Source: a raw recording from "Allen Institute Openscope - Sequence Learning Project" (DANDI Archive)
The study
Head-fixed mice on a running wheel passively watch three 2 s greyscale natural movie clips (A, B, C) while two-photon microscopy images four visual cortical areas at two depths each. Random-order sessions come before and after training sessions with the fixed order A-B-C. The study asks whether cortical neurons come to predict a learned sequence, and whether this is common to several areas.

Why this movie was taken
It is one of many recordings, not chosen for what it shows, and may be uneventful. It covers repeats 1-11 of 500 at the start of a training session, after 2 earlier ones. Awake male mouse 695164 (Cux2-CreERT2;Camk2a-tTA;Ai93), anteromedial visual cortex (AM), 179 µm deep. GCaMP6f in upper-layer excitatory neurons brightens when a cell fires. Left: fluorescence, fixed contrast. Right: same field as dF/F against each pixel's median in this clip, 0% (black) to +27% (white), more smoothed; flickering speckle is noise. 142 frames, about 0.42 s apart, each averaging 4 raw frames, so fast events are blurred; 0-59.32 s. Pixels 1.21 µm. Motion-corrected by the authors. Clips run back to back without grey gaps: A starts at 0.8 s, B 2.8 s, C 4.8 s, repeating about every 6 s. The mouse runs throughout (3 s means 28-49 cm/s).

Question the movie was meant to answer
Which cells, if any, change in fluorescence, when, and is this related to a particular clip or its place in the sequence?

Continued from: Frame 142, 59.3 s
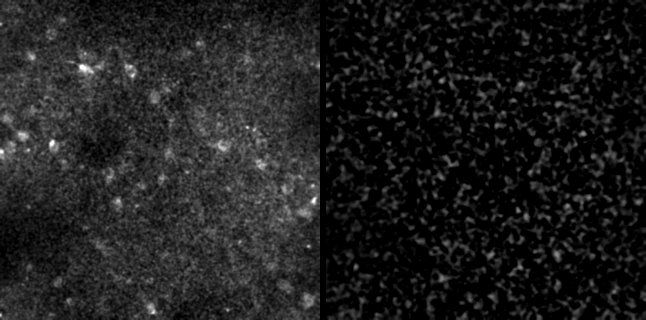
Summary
Upper-layer excitatory neurons in AM combine visual input with recurrent, feedback and running-related signals. Their spiking admits calcium, which GCaMP6f reports for several hundred milliseconds. Over this minute activity was sparse, with a few cells firing brief bursts while most somata stayed near baseline and the tissue stayed in focus and in register.

An upper-field neuron was active 1.0–1.3 s into all ten C presentations that reached this point, nine strongly (0.0, 5.9, 11.8, 18.1, 24.0, 36.2, 42.1, 48.0, 53.9 s) and one weakly (29.9 s). An edge cell by the vessel shadow rose only in A: strongly in the first five presentations, weakly in two, not clearly in two, then strongly at 55.1 s. An opposite-edge cell rose about 1 s into most A presentations and again, more weakly, as C began. Patchy neuropil signal appeared at all ten B-C boundaries. The central cell was active repeatedly until about 9.7 s, then only occasionally. The early-B pair at 3.4–3.8 s did not hold up: the edge partner also fired in C, and the lower-corner cell fired at many points of the sequence.

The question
Largely answered for timing. The upper-field cell is related to C, with weaker or rarer firing about 1 s into B (9.7, 16.0, 27.8, 34.1 s) and once in late A (20.2 s). The edge cell is related to A. The crescent cell fires only in mid-C but in six of ten; a cell near the upper cluster fires 0.6–0.9 s into some As (13.5, 43.8, 49.6, 55.5 s), and a source near the lower border as some Cs begin (10.9, 29.0, 53.0 s, weakly 58.9 s). This movie alone cannot separate content from place. In a random-order recording of the same field a day later, what appears to be the same edge cell fired in five of seven A presentations, including A after a grey screen, and not outside A, so it follows A's content rather than its place. The upper-field cell was silent there, with the mouse at rest, so its dependence on content, place or running is open. Bursts at clip boundaries (8.8, 18.9, 37.0, 42.9 s) cannot be assigned, and no cell clearly anticipates.

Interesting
1. Patchy signal recurs in one upper-field region within about 0.2 s of every C onset, weakest at 34.9 and 46.7 s, and usually fades within half a second. Shared axonal or dendritic input evoked by C's onset is likeliest; late-B drive or expectation remain possible, and tissue movement is unlikely because somata do not shift then. It was not locked to C the day before or after, when the mouse was mostly at rest, so running may gate it. High confidence in timing, low in cause. Test by averaging all 500 repeats by running state and imaging labelled feedback axons.

2. The brightest upper-cluster neuron, with visible processes, shows no clear dF/F event all minute. It is not damaged or silent: in the random-order recording a day later it fired strongly, lighting its dendrites. High GCaMP expression with rare firing is likely. Test with a structural marker and longer recordings.

3. The central cell fires repeatedly for about 10 s, then rarely. It may follow arousal or adapt after session onset; speed does not fall then, so running alone is a poor explanation. In other mice, running often goes with reduced activity in AM, though cells vary [PMC8967903]. Low confidence from one episode. Test against pupil and wheel traces, and across other session starts.

